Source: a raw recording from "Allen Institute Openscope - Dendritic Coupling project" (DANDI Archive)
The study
The collection was made to test predictive coding theories, asking whether coupling between distal apical dendrites and cell bodies of pyramidal neurons depends on how well visual input matches predictions. Mice were habituated to Gabor sequences and natural movies, whose patterns were violated in later sessions.

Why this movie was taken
It is one of many recordings, not picked for its content, and may be uneventful. An awake, head-fixed female mouse (698808, Rbp4-Cre;Camk2a-tTA;Ai93, 107 days old), free to run on a wheel, views movies in their habitual forward direction. GCaMP6f in layer 5 pyramidal neurons of visual area PM brightens when calcium rises. Two planes were imaged simultaneously by two-photon: left, nominal depth 20 µm, aimed at apical dendrites; right, 323 µm, aimed at cell bodies. Bright cells may ghost at the same spot in the other panel. Clip 0 to 50.11 s, 160 frames, each averaging 3 raw frames (9.5 Hz), about 0.3 s apart. Movies: 'Touch of Evil' 0.8–9.8 and 10.8–19.8 s, 'flower' 20.8–29.8, 'Touch of Evil' 30.8–39.8, 'worms' 40.8–49.8; blank between. Mean running speed is 0 cm/s until 7.5 s, then 14–49 cm/s across later 2.5 s bins. Motion-corrected and denoised by the authors; fixed contrast set separately per panel, gamma 0.7; scale unknown.

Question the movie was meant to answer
How does calcium activity in each plane vary over time, and does it relate between planes, to the movies or to running?

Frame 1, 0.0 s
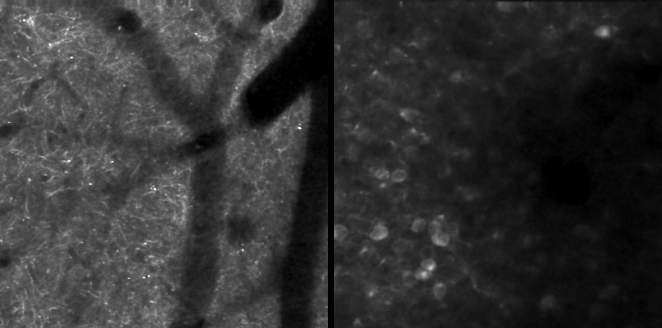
Layer 5 pyramidal neurons of visual area PM are being sampled at both ends: their apical tufts just beneath the pia and their cell bodies about 300 µm deeper. The tufts are known to receive much feedback from other cortical areas, while basal dendrites receive more local and feedforward drive. Dendritic calcium spikes and back-propagating action potentials can link the two compartments, and GCaMP6f reports the resulting calcium rises over hundreds of milliseconds. The experiment asks how tightly tuft and soma are coupled while the mouse watches familiar movies and, later, runs.

In the shallow plane, fine labelled processes form a dense felt with scattered bright puncta, probably dendritic segments or spines, though some could be axons. Unlabelled blood vessels cut through it as dark branches. In the deep plane, several somata appear as rings because GCaMP6f is largely excluded from the nucleus, and a thin neurite runs near the lower group. The poorly lit region seen in the close-up lies partly below the large surface vessels, which probably absorb and scatter light, so its dimness does not show silent neurons.

The mouse is standing still before the first movie. A few somata are brighter than their neighbours, but one frame cannot separate activity from stronger expression, so this is only a baseline.

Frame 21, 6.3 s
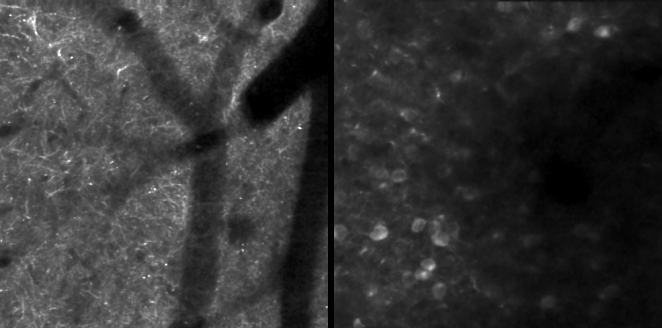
Between 5.4 and 6.3 s, calcium rises in a few tuft branches and at least one soma, while most labelled structures change little. In the tuft plane, several short dendritic segments in one neighbourhood brighten sharply. They could be branches of one neuron's tuft crossing the plane, lit by a dendritic calcium spike or back-propagating action potentials, but separate neurons firing together would look similar.

In the soma plane, a neuron beside the bright upper cell lights up, and a thin process and another soma also brighten. None sits opposite the lit tufts, so ghosting is unlikely; whether any belongs to the same neuron cannot be told.

Earlier, two neighbouring puncta brightened by 2.2 s and faded by 6.3 s without an obvious change in nearby branches, suggesting local activity in spines or perhaps axonal boutons.

'Touch of Evil' has played since 0.8 s without an obvious population-wide onset response. Running has not begun, so locomotion did not cause this event, though rising arousal could contribute.

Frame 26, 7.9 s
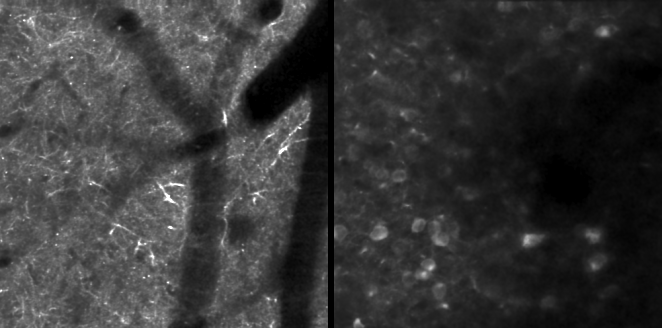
Tuft and soma compartments now become active almost together. By 7.9 s, calcium rises sharply in many dendritic segments on both sides of the central vessel and in three somata beneath the dim region, confirming that those cells were not silent. A few branches and one of these somata were already brightening faintly at 7.6 s, so about 0.3 s sampling cannot show which compartment led. The somata do not sit opposite matching bright tufts, arguing against ghosting.

Apical dendrites usually rise roughly vertically, so some of these tufts may belong to the active somata. Bursts with back-propagating spikes, perhaps reinforced by dendritic calcium spikes, would light both, but no connecting trunks are visible. Most other somata barely change.

Running begins in the 7.5–10 s bin, so arousal or locomotor input is a candidate; film content is another. The earlier tuft event has faded, and one separate branch flared near 6.9 s without this wider recruitment.

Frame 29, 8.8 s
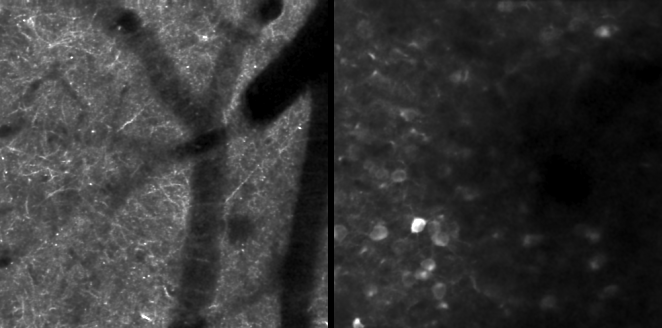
The burst seen in both planes now ends, and activity passes to other cells. The lit tuft branches hold their calcium through 8.2 s, then most drop to near baseline by 8.5 s. The three somata beneath the dim region fade more gradually, and the lowest is still slightly raised at 8.8 s. Thin dendrites probably clear calcium faster because of their high surface-to-volume ratio, though longer somatic firing would look similar.

At 8.2 s, separate branches beside the upper vessel light up and then fade. A deeper soma at a nearby lateral position brightens modestly at about the same time, making them a possible but unproven tuft–soma pair. By 8.8 s, one soma in the lower group flares within a single sampling step, probably from a spike burst. Two other tuft segments also brighten, but nothing links them to it.

'Touch of Evil' is still playing and this bin includes running, so neither is holding these cells uniformly active.

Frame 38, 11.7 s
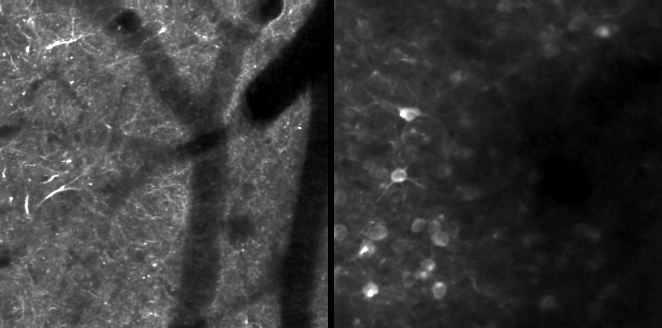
A second burst of tuft and soma activity builds at the end of this interval. By 11.3 s, calcium has risen in a few tuft branches and one lower-group soma; by 11.7 s, many more branches and at least three further somata have joined. Processes radiating from one of these somata, probably basal dendrites, brighten with it, consistent with back-propagating spikes. Branches and somata occupy a similar lateral region, so some may belong to the same neurons, but no trunks link them. Their shapes differ, arguing against ghosting.

The neuron that flared at 8.8 s stays bright through 9.5 s and returns near baseline by 10.7 s, consistent with firing stopping and slow calcium and indicator decay. Around 9.8 s, tuft branches near the upper vessels and an edge soma also brighten, around movie offset.

The second burst begins about half a second after the film restarts at 10.8 s, and the mouse is now running. Visual onset, locomotion or both could contribute; the first onset, at rest, recruited no obvious equivalent.

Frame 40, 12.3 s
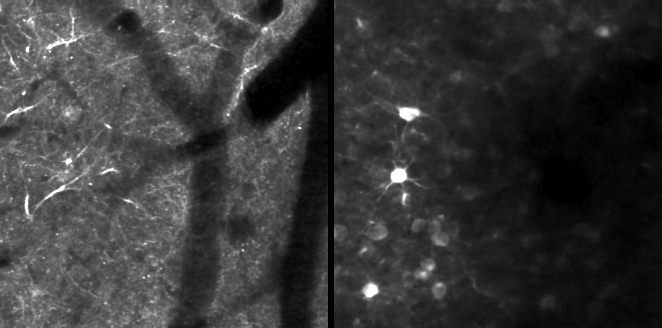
The second burst reaches a stronger, more selective phase: a few layer 5 neurons keep accumulating calcium while others already recover. The central lower-group neuron climbs steadily to 12.3 s, probably through sustained or repeated spiking. Its ring fills in, but this is probably display saturation and out-of-focus cytoplasmic signal rather than GCaMP6f entering the nucleus. Its long, thin lower process peaks at 12.0 s and then dims while the soma still rises, consistent with faster dendritic clearance. A short segment beneath it brightens most at 12.3 s, either a locally active dendrite or another cell's process. A neighbouring soma near the lower edge of the group fades from 11.7 s onward.

In the tuft plane, some segments dim as calcium rises along longer stretches of others, including branches beside the large vessel. Tufts and somata are therefore active over the same second, but with differing time courses, and pairing remains unproven. The film and running both continue, so neither can be isolated as the drive.

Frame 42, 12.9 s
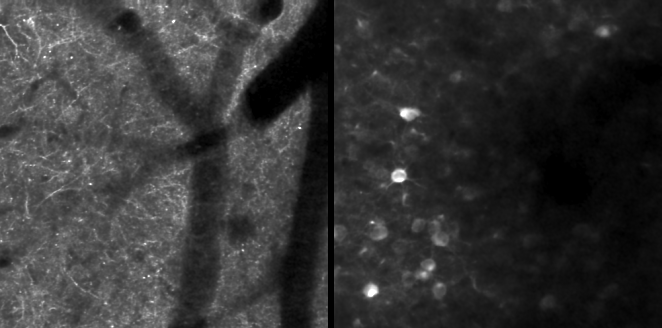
The second burst now ends, and the tufts again recover before the somata. Most lit tuft branches, including those beside the large vessel, lose much of their calcium signal by 12.6 s and are near baseline by 12.9 s. The central neuron still looks saturated at 12.6 s, then dims enough for its dark nucleus to reappear, supporting the view that its filled-in ring was not GCaMP6f entering the nucleus. Its basal dendrites and the short segment beneath it fade too, while the soma and two other active somata remain bright. Faster dendritic clearance could explain this, as at 8.5 s, but tuft input or spikes stopping before somatic firing would look similar.

Recovery is not uniform: by 12.9 s, a thin branch at the edge of the tuft plane brightens as its neighbours fade, probably the tuft of a different neuron or a locally active branch. No soma shows a comparable new flare.

The film is still playing, so its presence alone does not sustain the burst.

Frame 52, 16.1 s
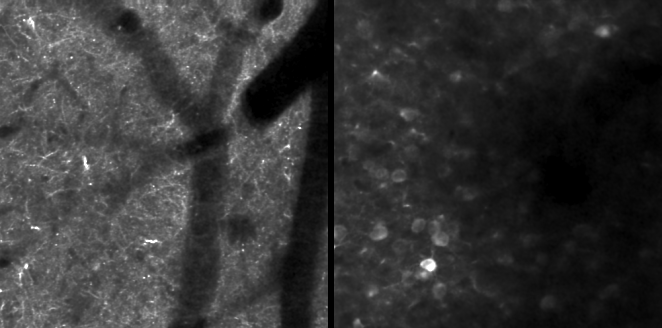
Layer 5 activity falls into a lull of roughly two seconds, then a new burst recruits a different mix of cells. The three somata left bright by the second burst lose most of their calcium signal by 13.6–13.9 s and approach baseline by about 15 s, as expected once spiking stops and calcium is cleared. The edge tuft branch stays lit through 13.9 s and fades by 15.1 s. No soma matches this time course, so its activity was either local or driven by a neuron whose soma lies outside the deep plane. A small soma beside the central neuron brightens modestly around 15.1 s.

Between 15.4 and 16.1 s, many tuft segments on both sides of the vessels light up, while only one lower-group soma flares strongly, with a short process above it that may be its proximal apical dendrite. Separate tufts firing together suggest shared input, with most of their somata probably unsampled.

The film and running continue through both lull and burst, so neither alone sets the timing; a particular scene or an arousal change could.

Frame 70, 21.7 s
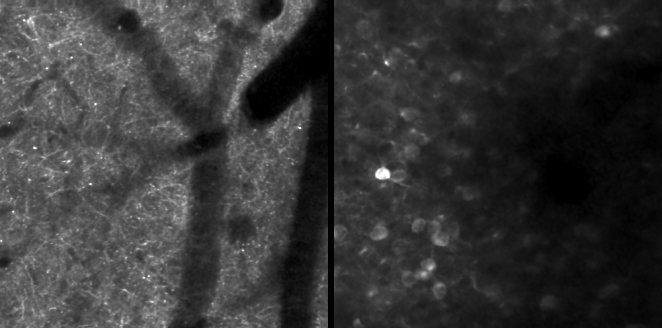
Activity in layer 5 moves between small sets of neurons, and one of them now repeats its earlier timing. The burst at 16.1 s is largely gone from the tufts by 17.0 s, while its lower-group soma is dimmer but still raised, repeating the earlier recovery pattern.

By 18.0 s, long tuft branches light up beside the large and central vessels, together with an upper soma; they are near baseline by 18.6 s, when that soma remains slightly raised. At 18.9 s, the lower-group soma that flared at 8.8 s flares again. Both flares begin about 8 s into 'Touch of Evil', and the same soma at the lower edge is bright both times, so that part of the film is a likely drive. Another lower soma and a thin tuft branch follow, with no traceable pairing. The three somata of the 7.9 s burst stay silent at the matching film point, so that burst was more probably tied to the start of running.

Activity is sparse through the blank. By 21.7 s, about a second into 'flower', one soma of a touching pair flares with a probable basal dendrite, but its partner does not, arguing against a uniform drive. Its tuft may lie outside the imaged plane, or its spikes may have spread there only weakly.

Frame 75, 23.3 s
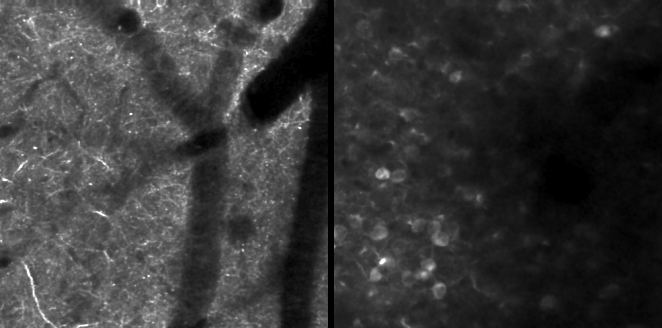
A new burst recruits tufts one after another over about a second, as the neuron that flared at 21.7 s slowly clears its calcium. The first tuft branches brighten at 22.4 s, left of the central vessel. By 23.0 s a long branch and several shorter segments have joined, and by 23.3 s the activity includes branches around the upper vessels and beside the large one. This wide spread and staggered onset suggest several neurons sharing input rather than one tuft.

In the soma plane, a compact structure in the lower group brightens faintly at 22.7 s and strongly by 23.0 s. It is smaller than a soma and has thin processes nearby, so it is probably a dendritic trunk, either of the soma beneath it, which brightens by 23.0–23.3 s, or of a deeper neuron. It lies laterally near the long tuft branch, making them a plausible but untraced pair.

Few somata join, so most source cells probably lie outside the plane. 'Flower' and running both continue, leaving the trigger unresolved.

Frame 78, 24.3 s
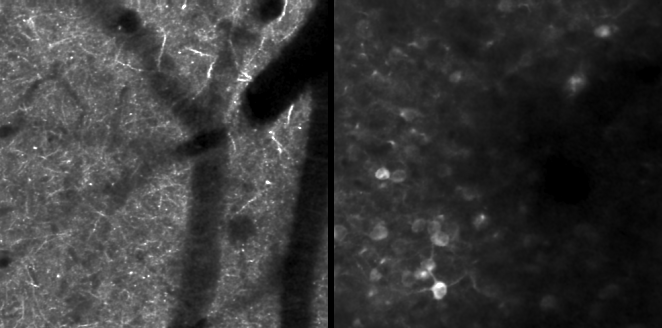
One set of tufts shuts off as another switches on, so this is a handover between neurons rather than one sustained burst. The long tuft branch and most of its lit neighbours lose their calcium signal by 23.6 s. The probable trunk in the lower group dims through 24.0 s and is near baseline by 24.3 s. Its slower decay fits a thicker dendrite and keeps their pairing plausible, though still untraced.

By 24.0 s, branches between the upper vessels light up, and by 24.3 s others beside and beyond the large vessel join. A cell body or thick dendrite in the dim region, faint at 23.6 s, is bright by 24.0 s. It lies laterally close to these tufts and precedes the branch nearest its position, arguing against ghosting and making it a candidate partner.

At 24.3 s, a lower-edge soma flares with several dendrites, consistent with a spike burst, but no obvious tuft branch lights above it. The flaring neuron of the touching pair, which had dimmed steadily until 23.3 s, brightens again to a second peak at 24.0 s, so it has fired a second time before its first calcium rise was cleared. 'Flower' and running continue throughout.

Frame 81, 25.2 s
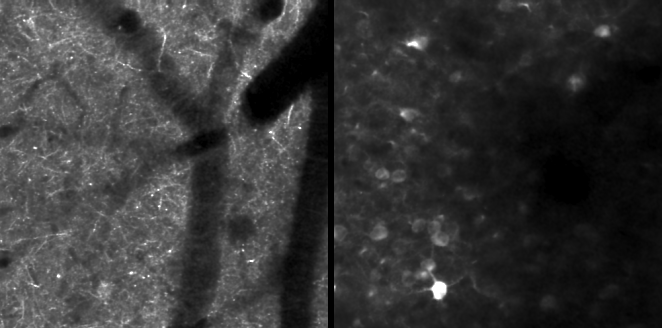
The tuft event now subsides while somatic activity continues and spreads to other neurons. The branches around the upper and large vessels hold their calcium through 24.6 s, and many then dim by 25.2 s. Other tuft segments, including a long thin branch on the far side of the central vessel, light up by 24.9 s, so activity moves on rather than stopping everywhere.

In the soma plane, the lower-edge neuron brightens further and saturates, probably through sustained spiking. A diffuse glow directly opposite it in the tuft plane is probably its ghost, not tuft activity. The flaring neuron of the touching pair fades toward its partner's level, so its firing has probably dropped.

Two upper neurons are recruited in turn: one rises by 24.6 s, peaks near 24.9 s and begins to decline, while the other appears at 24.9 s and flares by 25.2 s. No matching tuft is evident for either. 'Flower' and running both continue, but the scene changes within the film, so visual content could still set this sequence.

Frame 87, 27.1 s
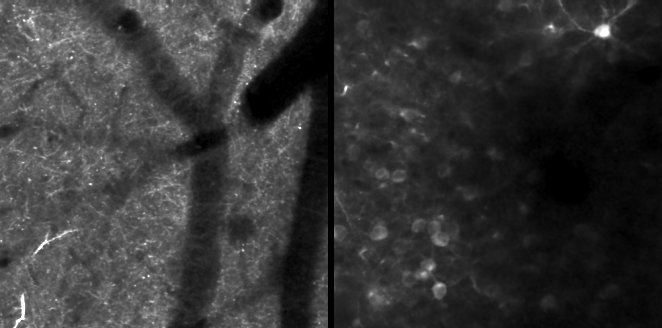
The burst at 25.2 s dies away, and after a brief lull a small set of layer 5 neurons takes over in both planes. The tuft branches by the upper and large vessels lose most of their calcium signal by 25.5 s. The saturated lower-edge neuron recovers more slowly: its dendrites fade first, and its dark nucleus and ring are visible again by 27.1 s.

An upper-edge soma, already moderately bright, then ramps up over more than a second from about 25.8 s and lights a star of dendrites by 27.1 s. So gradual a rise suggests repeated spiking rather than one brief burst. The dendrites are probably basal ones invaded by back-propagating spikes. No tuft branch above it lights, although the large vessel hides much of that region.

In the lower tuft corner, faint segments appear from 25.8 s, and two thick branches brighten intensely by 27.1 s, suggesting a strong dendritic event. Thin processes and a diffuse patch at nearby lateral positions in the deep plane brighten from 26.8 s. Their differing shapes make ghosting unlikely for most, so they may share a source neuron, but this is untraced. 'Flower' and running continue throughout.

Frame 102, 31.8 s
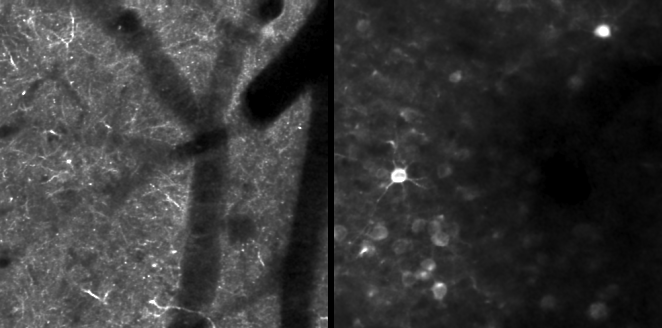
Layer 5 tufts fall largely quiet for about two seconds while a few somata fire in turn, and then a broad burst engages both planes and repeats part of an earlier one. The two intense corner branches dim by 27.7 s and are near baseline by 28.7 s. The upper-edge neuron's dendrites fade by 29.6 s, yet its soma still looks saturated at 31.8 s, through continued firing or slow clearance that saturation hides. The diffuse glow directly opposite it in the tuft plane is probably its ghost.

Around 29.6 s, three somata brighten, and another follows at 29.9 s, with little matching tuft activity.

'Touch of Evil' restarts at 30.8 s. By 31.8 s, the central neuron that saturated at 12.3 s flares again with its basal dendrites, preceded once more by the elongated lower-group structure that lit at 11.3 s. Several tuft branches from that burst relight with them. The same cells thus respond about a second after two onsets of the same film, both during running, which points to the opening scenes as a drive. The match is partial: two other somata that saturated at 12.3 s stay dim, and new tuft branches join. No trunk links the repeated branches to the repeated soma.

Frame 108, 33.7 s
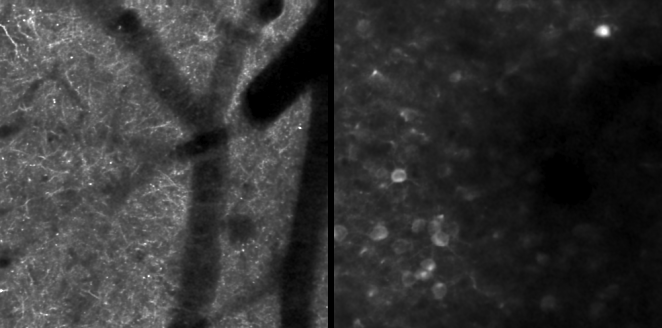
The burst that followed 'Touch of Evil' onset peaks near 32.1 s and then ends, with dendrites recovering before the soma, as in earlier bursts. The flaring neuron saturates at 32.1–32.5 s. Its radiating basal dendrites are brightest at 32.1 s and largely gone by 32.8 s, while its nuclear shadow returns and the soma keeps dimming through 33.7 s. Slower calcium kinetics in the soma than in dendrites are known in layer 5 cells of V1 (PMC6974354). Most lit tuft branches are near baseline by 32.8 s.

During this decline, a short thick tuft segment near the upper vessel and a thin upright process at a nearby lateral position in the deep plane both appear at 32.1 s and fade after 32.5 s. The deep process may be the apical trunk of a neuron whose soma lies below the plane. Differing shape and position argue against ghosting, but the link is untraced.

By 33.1–33.7 s, the edge tuft branch that lit at 12.9–13.6 s lights again, in both cases roughly 2 to 3 s into 'Touch of Evil'. Tuft activity too therefore recurs at a fixed point in the film, after the onset burst has ended. A small deep structure brightens at 33.7 s, probably the start of another event.

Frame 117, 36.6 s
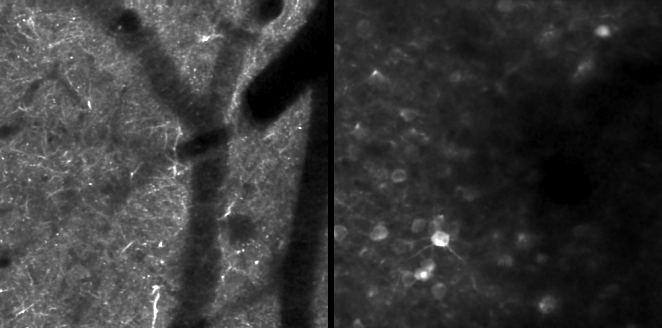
One burst joins several tuft branches with a compact deep structure, and a different burst then replaces it. At 34.0 s, long tuft branches left of the central vessel light up as a compact structure with an upright process flares in the lower group. It is probably an apical trunk or a small soma, and it is not the trunk-like structure of the 23.0 s event, which stays dark; the lit tuft branches also differ. The tufts peak by 34.4 s and the structure at 34.7 s, an order that its larger volume could produce. The pale ring beneath it brightens too, perhaps partly by scattered light. A shared source neuron is possible but untraced. The corner branches lit at 33.7 s are already dim by 34.7 s, so they probably belong to another event.

Most tufts are quiet by 35.3 s. At 36.2 s, a neuron just below the compact structure flares with its basal dendrites. A thick tuft branch low beside the central vessel and a soma beneath the dim region also brighten; many more branches around the vessels join by 36.6 s. The compact structure stays dim, so it is probably not this neuron's trunk. A tuft cluster between the upper vessels had also lit at 16.4 s, at nearly the same point of 'Touch of Evil', another sign that the film times this activity.

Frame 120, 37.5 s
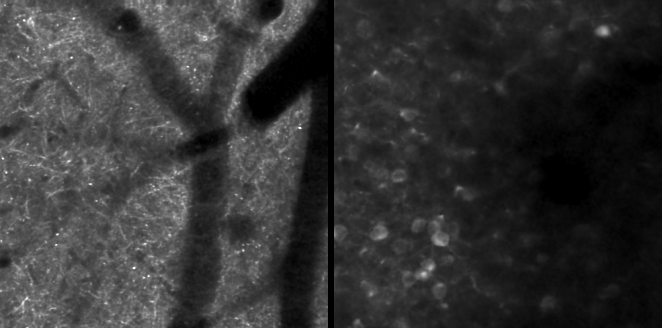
The burst of 36.6 s ends almost as soon as it peaked, and the tufts again clear their calcium before the somata. The lit branches around the vessels, including the bright lower segment beside the central one, are already dimmer at 36.9 s and mostly near baseline by 37.2 s. The neuron that flared at 36.2 s dims by 36.9 s and its nuclear shadow becomes clear, but its soma is still slightly raised at 37.5 s, when only traces of its basal dendrites remain. The cell below it and the soma beneath the dim region also fade. Spiking has probably stopped in all of them, leaving calcium removal and slow indicator decay.

A smaller set takes over. A hooked structure above the lower group, perhaps a dendrite or part of a soma, brightens from 36.9 s, peaks at 37.2 s and is already dimming at 37.5 s. A thin tuft branch beside the central vessel brightens briefly at 37.2 s; no link can be traced.

The film and running both continue, so the burst ended without either stopping; a change of scene or the network's own dynamics could have ended it.

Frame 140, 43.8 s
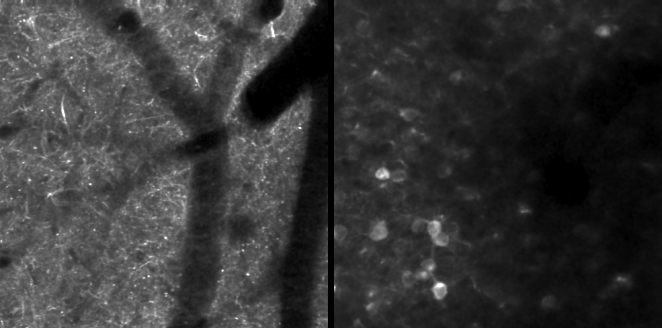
Layer 5 stays sparse through the film's end and the blank, and then 'worms' is followed by a series of bursts. An upper soma flares at 38.1 s with little tuft activity. By 39.1 s, the lower-group soma that flared at 8.8 and 18.9 s flares a third time, again about 8 s into 'Touch of Evil', and the same lower-edge soma brightens with it. That scene therefore very probably drives them. Tuft puncta right of the central vessel brighten from about 39.4 s, peak near 40.5 s in the blank and fade by 43.5 s, perhaps spines, boutons or dendrites in cross-section. No soma matches them.

'Worms' starts at 40.8 s. By 41.9 s, many tuft branches around the upper vessels and beyond the central one light, while few somata join. The delay of about a second resembles the bursts after two 'Touch of Evil' onsets, so an onset or early-scene response is plausible. By 42.5–42.9 s, a star of tuft branches lights in step with a diffuse deep cell toward the dim region. Both also lit together at 23.0–23.3 s, which makes a shared source neuron plausible, though untraced.

Somata then fire in turn: the left one of the lower group at 43.2 s, then one of the touching pair, a ring-shaped neighbour and a lower soma by 43.8 s, with fewer tuft branches lit.

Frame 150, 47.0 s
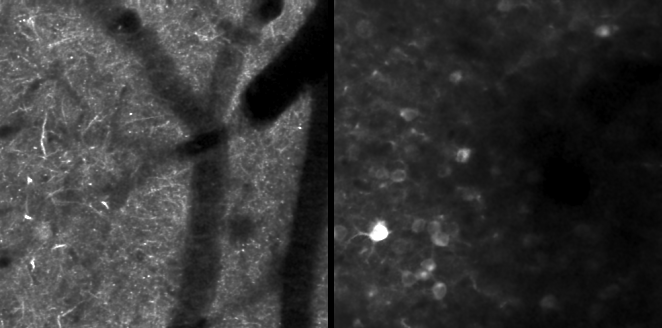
A strongly firing soma and scattered tuft segments become active together at the end of this interval. The left soma of the lower group jumps from near its resting level at 46.3 s to bright at 46.6 s and is saturated by 47.0 s, with radiating basal dendrites lit, probably through a strong spike burst. Over the same steps, a long branch and several short, thick tuft segments light up around its lateral position. Back-propagating spikes, perhaps with a dendritic calcium spike, would explain this if the apical dendrite rises vertically, but the trunk is untraced and the order unresolved. The diffuse glow directly opposite the soma is probably its ghost; the sharp, scattered segments are not.

Other neurons take part. The star of tuft branches and the diffuse deep cell that lit together at 23.0 and 42.9 s do so a third time at 46.3–46.6 s, making them the best supported tuft–soma pair so far. Another soma, toward the dim region, also flares.

Earlier, the 43.8 s burst fades largely by 44.4 s. At 45.1–45.4 s, a broader tuft burst lights branches around the vessels, together with an upper soma that peaks at 45.1 s; the branches mostly fade by 46.0 s, before the soma. 'Worms' and running continue, and a single showing cannot separate them as triggers.

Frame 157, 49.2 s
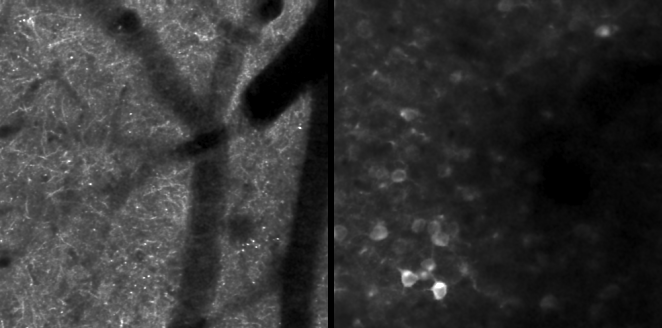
The strong burst ends and, after a brief second tuft event, two somata accumulate calcium while the tufts stay mostly quiet. The tuft segments around the saturated neuron lose most of their signal by 47.3 s. Its soma dims more gradually over the next second, as its basal dendrites fade.

By 47.6 s, different tuft branches light around the upper and large vessels and along the lower part of the central vessel, then most fade by 48.5 s. The lower branch is the one that lit at 36.2–36.9 s, and the soma beneath the dim region that lit then brightens with it again. One event came during 'Touch of Evil' and the other during 'worms', so a shared scene does not explain the repeat, and a common source neuron is plausible. The lower soma of the group brightens nearby in time but did not join at 36.6 s, so it is a weaker candidate.

That lower soma's calcium is highest at 49.2 s, and a neighbouring soma rises from about 48.2 s, probably through continued spiking in both. Only the puncta right of the central vessel, the same ones that lit near 40.5 s, brighten then. Somatic firing may therefore outlast or occur without tuft calcium, although their tufts may be unsampled. 'Worms' continues throughout.

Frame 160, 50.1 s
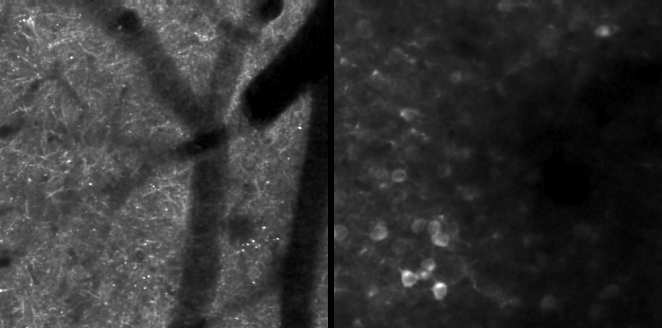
Layer 5 winds down as 'worms' ends at 49.8 s, with no broad offset response in either plane by 50.1 s. The lower of the two somata that had been accumulating calcium dims from 49.5 s, and its shape becomes clearer; its neighbour holds until 49.8 s and has only begun to dim. Both remain well above their neighbours, so their firing has probably slowed or stopped while calcium clearance and indicator decay lag behind. The lower soma's decline starts before the film ends, so film offset did not begin it.

The tufts stay mostly quiet, and the puncta right of the central vessel stay lit.

Across the clip, the two planes tend to recruit new activity in the same 0.3 s step, and tufts usually recover first, but somata also fire without visible tuft partners. No trunk was traced, so coupling within single neurons remains plausible rather than shown. Part of the activity follows the film: the central neuron flared about a second into two showings of 'Touch of Evil', another soma about 8 s into all three, and some tuft branches repeated too. Activity was sparse until running began, but its later rise and fall did not track running speed.

